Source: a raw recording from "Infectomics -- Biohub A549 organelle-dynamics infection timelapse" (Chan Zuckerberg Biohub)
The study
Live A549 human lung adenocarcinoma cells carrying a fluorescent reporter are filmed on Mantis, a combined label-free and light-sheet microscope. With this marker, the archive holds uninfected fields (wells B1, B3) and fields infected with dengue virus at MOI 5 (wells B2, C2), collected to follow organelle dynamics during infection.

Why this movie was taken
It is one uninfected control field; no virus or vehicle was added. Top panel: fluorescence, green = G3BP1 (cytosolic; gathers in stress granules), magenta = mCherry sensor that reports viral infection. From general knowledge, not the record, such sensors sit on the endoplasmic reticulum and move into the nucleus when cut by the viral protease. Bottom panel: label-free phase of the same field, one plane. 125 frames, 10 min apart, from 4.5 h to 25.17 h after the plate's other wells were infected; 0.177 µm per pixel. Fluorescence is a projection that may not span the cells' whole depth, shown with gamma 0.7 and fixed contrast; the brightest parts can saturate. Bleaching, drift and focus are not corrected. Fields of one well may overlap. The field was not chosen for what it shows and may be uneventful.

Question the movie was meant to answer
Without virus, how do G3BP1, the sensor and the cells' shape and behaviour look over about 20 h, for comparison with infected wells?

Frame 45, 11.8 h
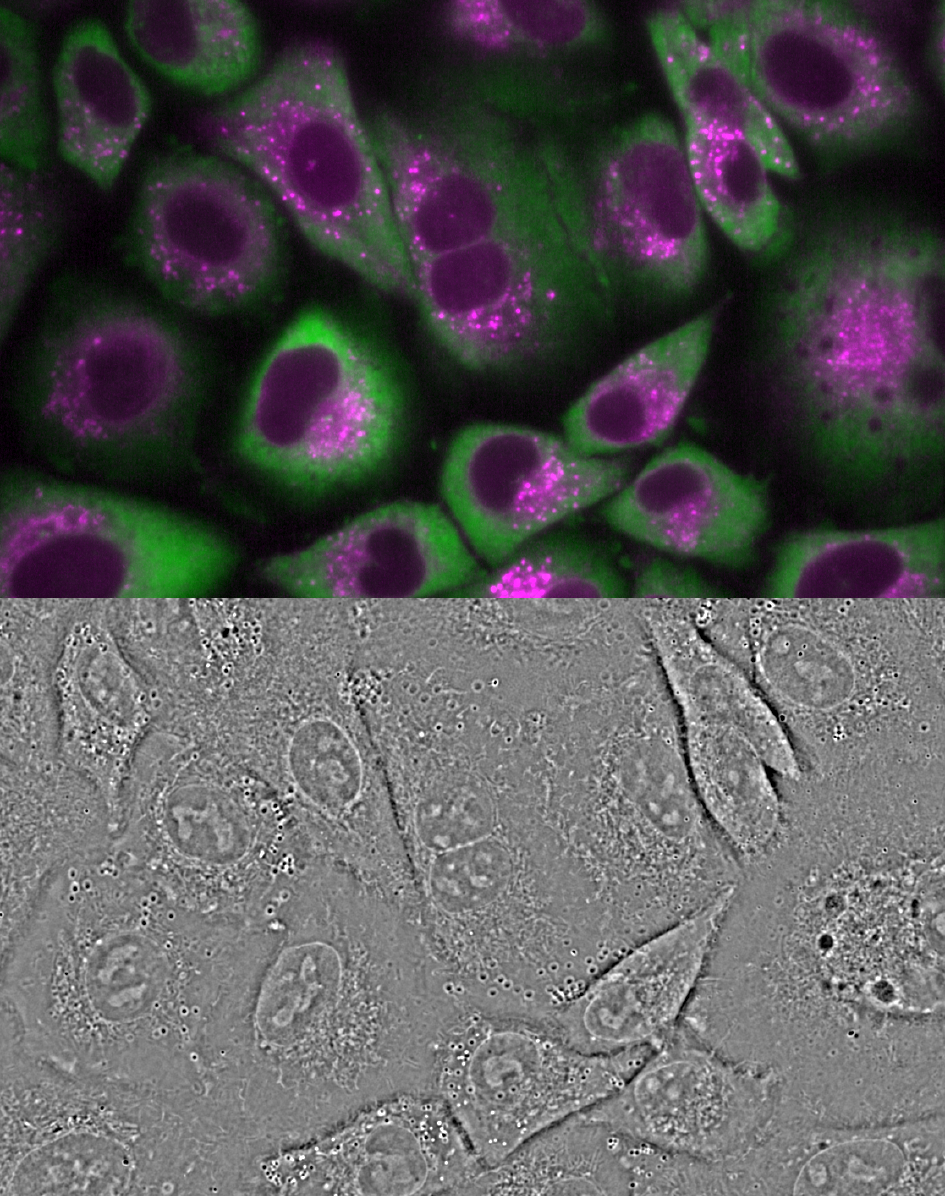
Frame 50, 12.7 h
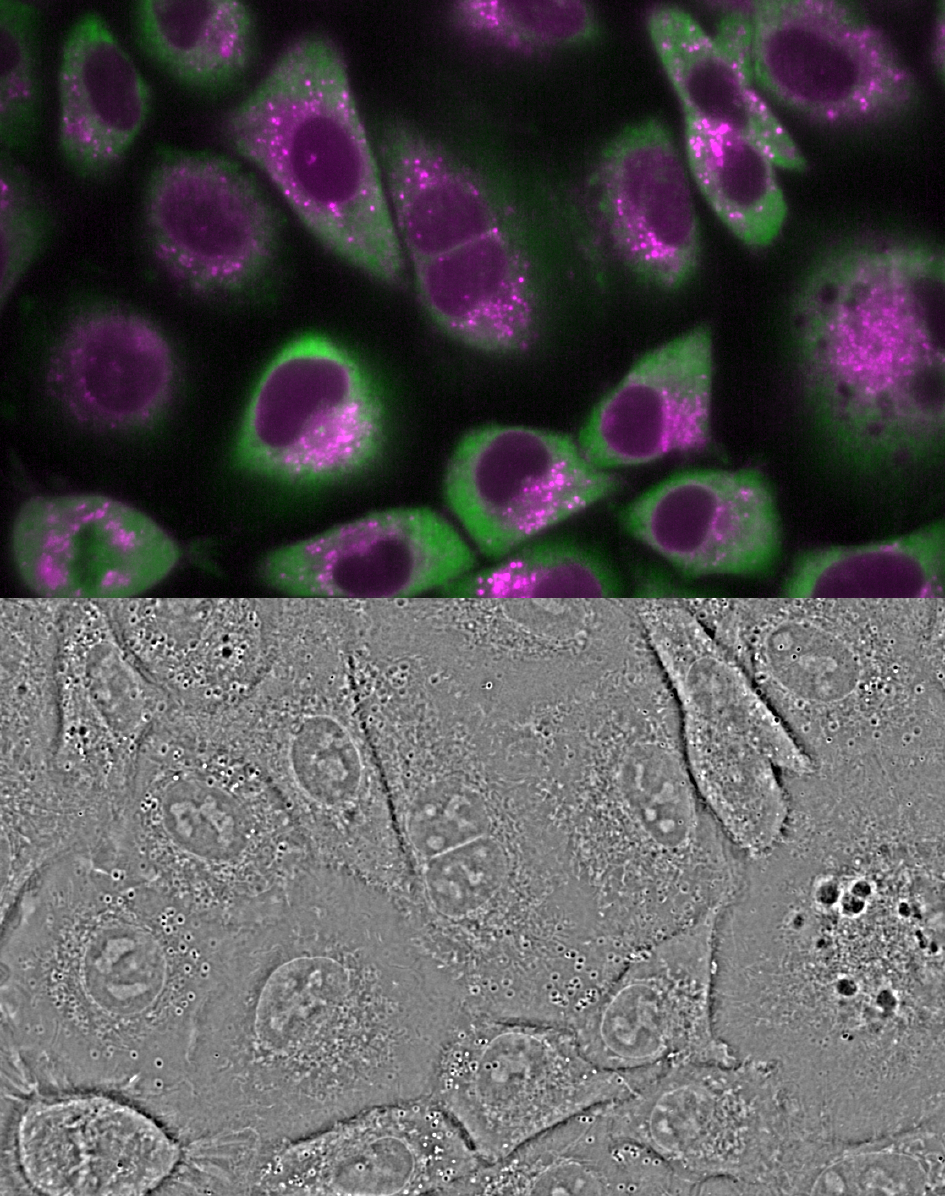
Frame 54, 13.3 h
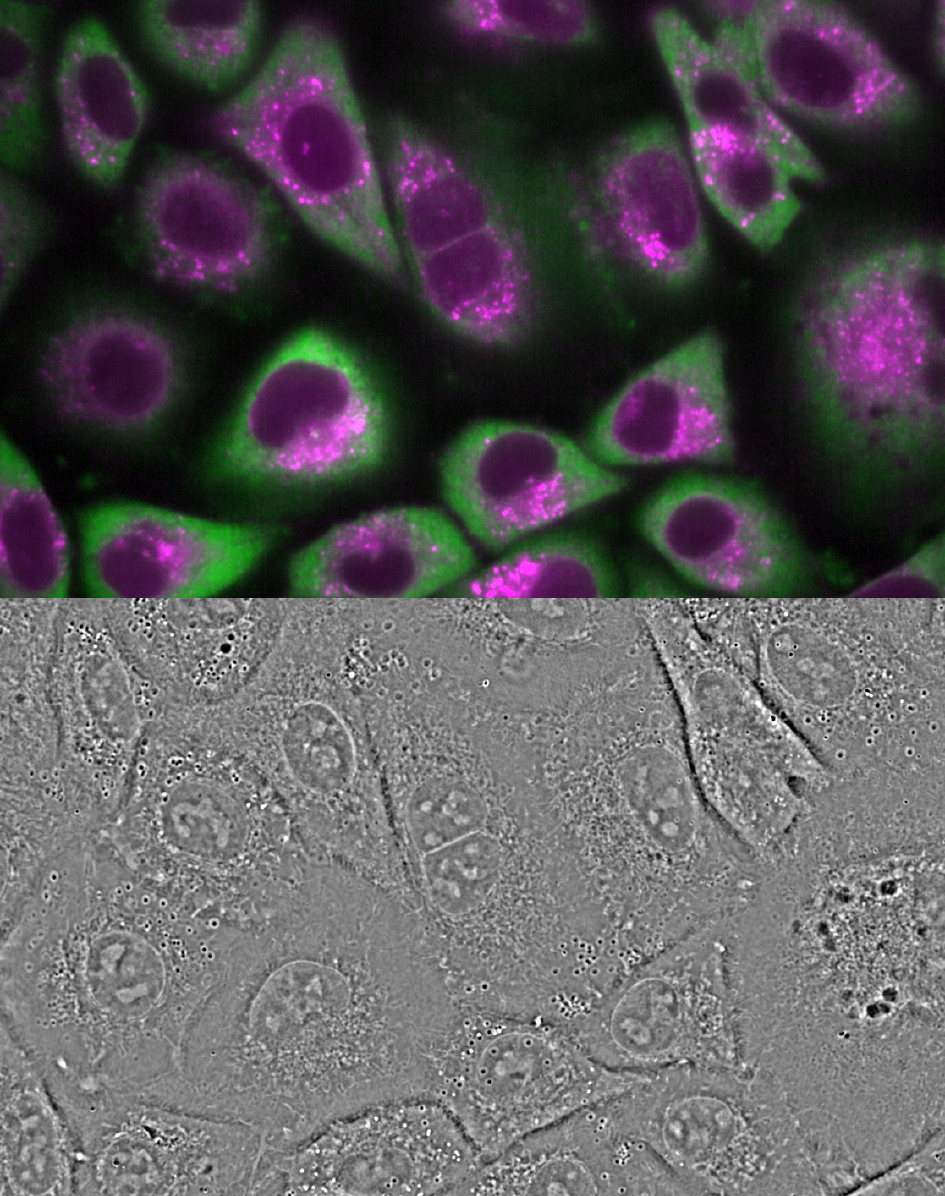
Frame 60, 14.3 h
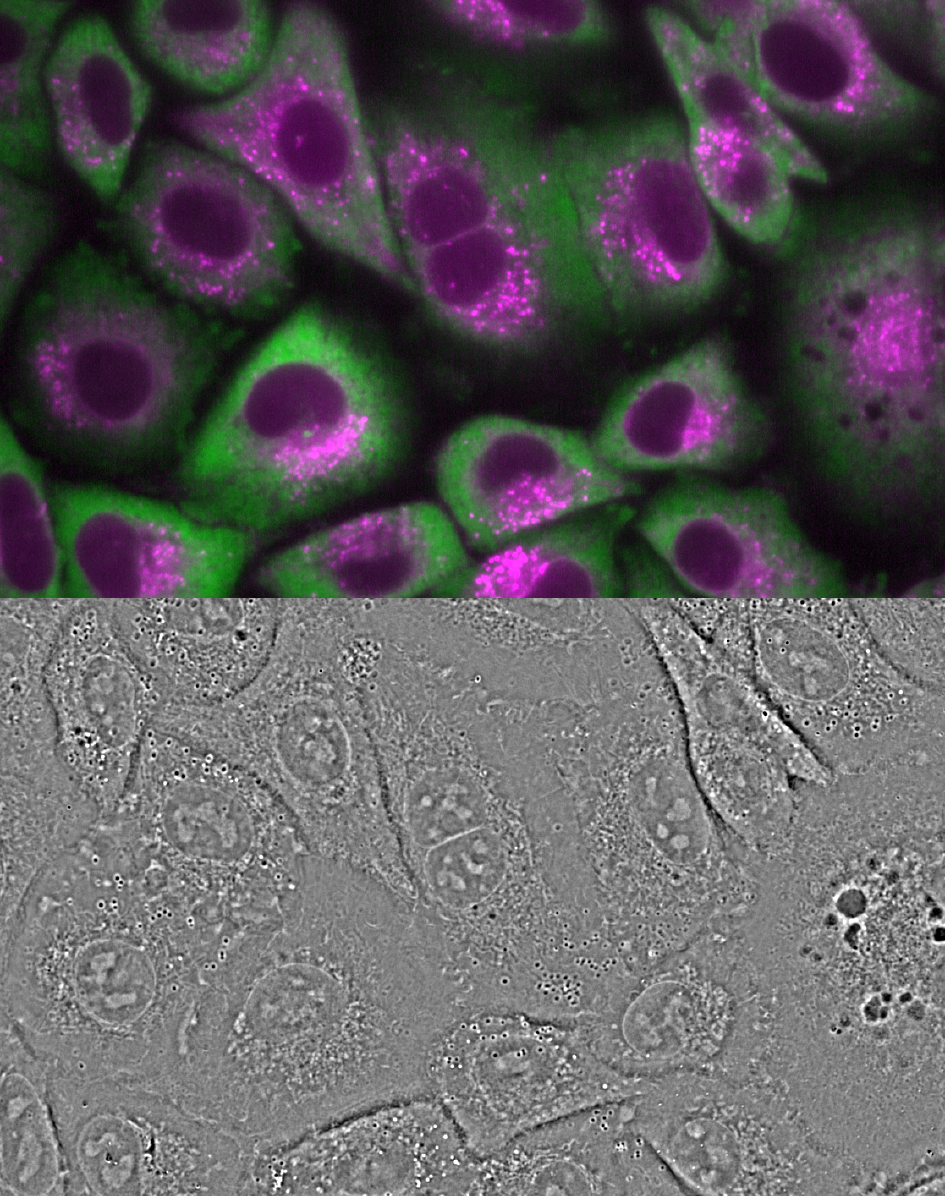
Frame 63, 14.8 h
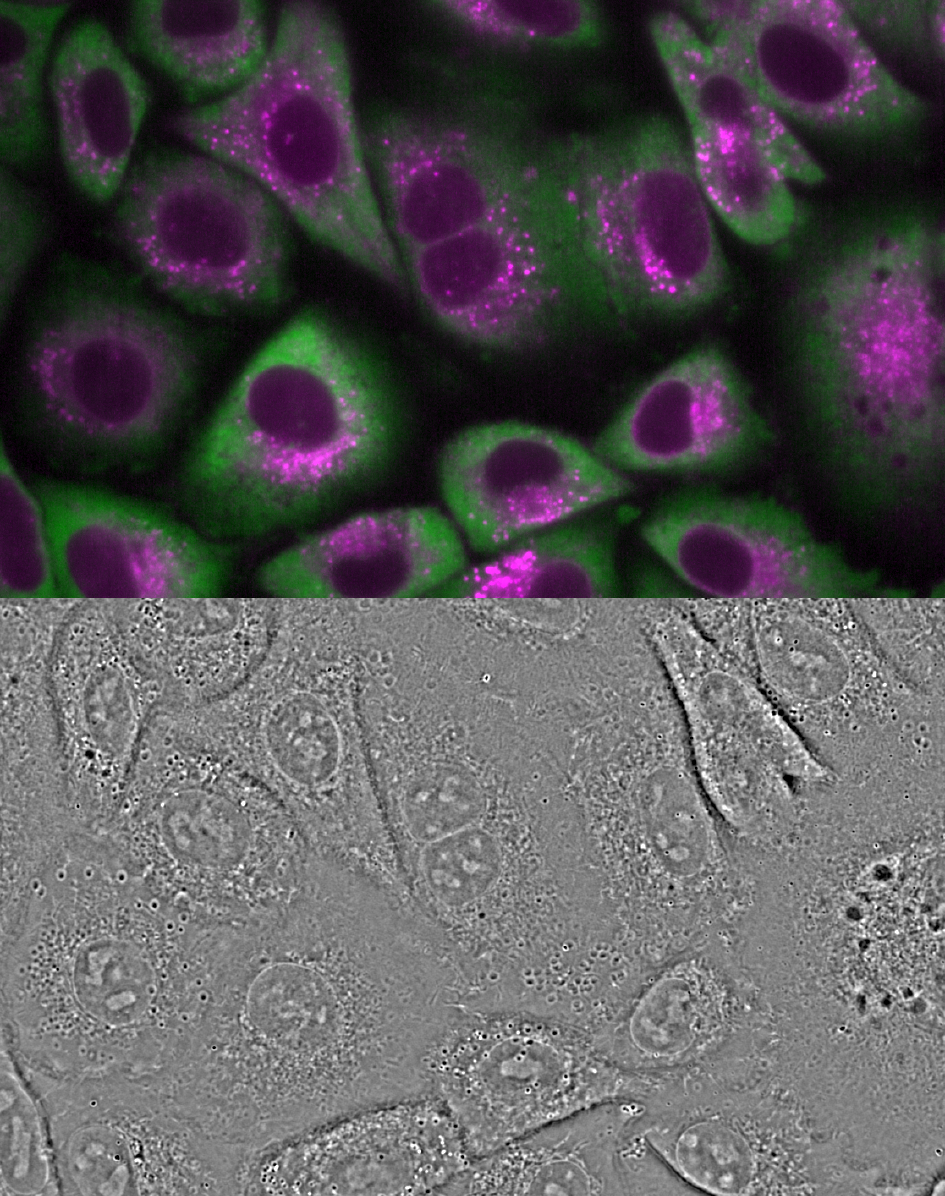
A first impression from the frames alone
One uninfected cell first builds an intranuclear sensor focus, then hours later persistent cytoplasmic G3BP1 foci. Frames: an irregular sensor focus inside this nucleus becomes compact and, by the notes' measure, goes from about 3 to about 6 times its nucleoplasm. From about 23.5-23.7 h the same cell gains about 20 sharp G3BP1 dots, first in its lower arm and then in the others, lasting to the end. The cell stays spread with clear nucleoli, and neighbours stay diffuse. Established: G3BP1 condenses with RNA when translation stalls. Inference: the two events may share a cause, such as failing proteostasis, reporter overload or chronic stress, with the nuclear focus as an early sign. One cell cannot exclude coincidence. It also matters as a control for both readouts.

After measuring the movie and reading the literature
Nuclear speck and green dots can occur separately
One intact uninfected cell slowly built a bright speck in its nucleus and about 17 hours later gained green stress-granule-like dots, but in a second field two cells had a speck without dots and one had dots, later lost, without a speck, so a common cause is not established.

The link could not be tested properly: there is one sensor-bearing control well, three dot-bearing cells, no markers and no depth. What was counted does not support it as an early sign, but a weak association remains possible.

Both halves of the observation are real, in one cell. A faint irregular sensor mark within the nuclear outline is measurable by about frame 9 and, with a dip near frame 61, reaches 5.6 times the nucleoplasm while compacting. At about 23-24 h the cell goes from 0-2 to 15-23 sharp G3BP1 dots, lower arm first, lasting to the end. Neighbours stay diffuse and sharpness does not jump. Nucleoplasmic sensor does not rise, unlike in infected nuclei.

In the field B_3_000000 the events come apart. A binucleate cell has a focus in one nucleus at frame 1 and at frame 125 without dots. A daughter cell gains a smaller focus without dots. A flat cell with a clean nucleus gains 9-17 dots at frames 107-114 and is back to 0-1 by frames 120-125, alive. A rounded cell has a sensor-filled cleft, then dots from about frame 101, then an isolated focus. So 2 of 4 focus or cleft cells had dots, and 2 of 3 dot cells had a focus or cleft. Against about 50 other cells this is enrichment, which counts against independence; without the discovery cell it is 1 of 3 and weak, and the foci were scored by eye.

The reversing cell suggests stress-granule-like condensation rather than permanent aggregation, in that cell only. All three onsets fall late in one well; light or culture stress is a guess. Two follow nearby deaths, but closer neighbours did not respond. No such dots were seen in the viewed frames of B_3_001001 or B1.

The focus may be an envelope infolding: averages show a weak green bar early, and the rounded cell shows a visible cleft. However, the like-for-like crosstalk check did not show extra green, and no rim connection is visible in the main cell, so a sensor aggregate is nearly as likely. The projection cannot create a growing, cell-tracking spot or the dots, but it could superimpose a structure above or below the nucleus.

No paper accompanies the record. Interphase infoldings (PMC5547041), granules in A549 G3BP1-GFP cells (PMC12978184) and small granules in uninfected bystanders (PMC8976915) are known. What is left is a control caveat: in this well, 3 uninfected cells showed G3BP1 dots, and at least 3 showed nuclear sensor specks; neither alone identifies infection.

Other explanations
1. Shared cause, or focus as an early sign: about 18%. For: order in the main cell; 2 of 3 dot cells have a focus or infolding; the enrichment above. Against: 2 of 4 focus cells without dots, 1 of 3 dot cells without focus; in the rounded cell the isolated focus (about f110) follows the dots (about f101), although the cleft precedes them. Follow-up after 25 h could still change the count.
2. Late well-level stress (light, medium) as trigger of the dots: about 40%, compatible with separate events. For: all 3 onsets at about 21-24 h. Against: most cells unaffected; B_3_001001, same well, shows none in the frames viewed.
3. Signal from dying neighbours: about 10%. For: a death at f108-110 precedes the main dots, and one at about f96-100 the rounded cell's. Against: closer neighbours stayed diffuse. Not tested statistically.
4. Infection: about 3%. Nucleoplasmic sensor does not rise, unlike C2.
5. Focus, projection or display artefact: under 3% for the existence of both structures; but projection could place a cytoplasmic or rim structure over the nucleus, so 'intranuclear' is not proven (about 10%), despite about 20 h of the mark staying within the nuclear outline.

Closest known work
Nearest for the focus: PMC5547041 (opened, passages). Same: nucleoplasmic reticulum in cultured cells, including untreated fibroblasts, can form in interphase; type II has a cytoplasmic core. Differs: lamin and lipid labels, saquinavir induction, no G3BP1.
Nearest for the dots: PMC12978184 (opened, passages). Same: A549 G3BP1-GFP knock-in cells, granules partly reversible over hours. Differs: drug-induced.
PMC8976915 (opened, passages): small, quickly disassembling G3BP1 granules in uninfected bystanders. Differs: calicivirus-infected cultures; here the well is uninfected.
PMC9640912 (opened, passages): ER-anchored NLS flavivirus reporter, no nuclear translocation in mock cells. Differs: U2OS; this archive's construct is not stated.
Abstract only: PMC9138870, transport defects independent of stress granules; PMC11619156, SFPQ aggregates induce persistent granules.
Left as new: only the description of 3 uninfected A549 cells with late dots, one reversing, and a few persistent sensor specks in controls.

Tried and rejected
Whole-field dot counts as prevalence: rejected, 3-15 false interior hits per frame. Automatic nucleus segmentation: partly failed (leaks into cytoplasm, misses the binucleate cell and the daughter cell, rim puncta score high), so the hand-calculated enrichment is only a rough guide. Crosstalk as source of green at the focus: not excluded; the averaged core-minus-annulus measure favours real green, the like-for-like single-frame measure does not. Infection, drift and defocus as causes: not supported. Frame 41 as start: too late, measurable by about f9. Not run: a test of distance to dying cells, a blind score of foci in all nuclei, a test of other uninfected fields not offered.

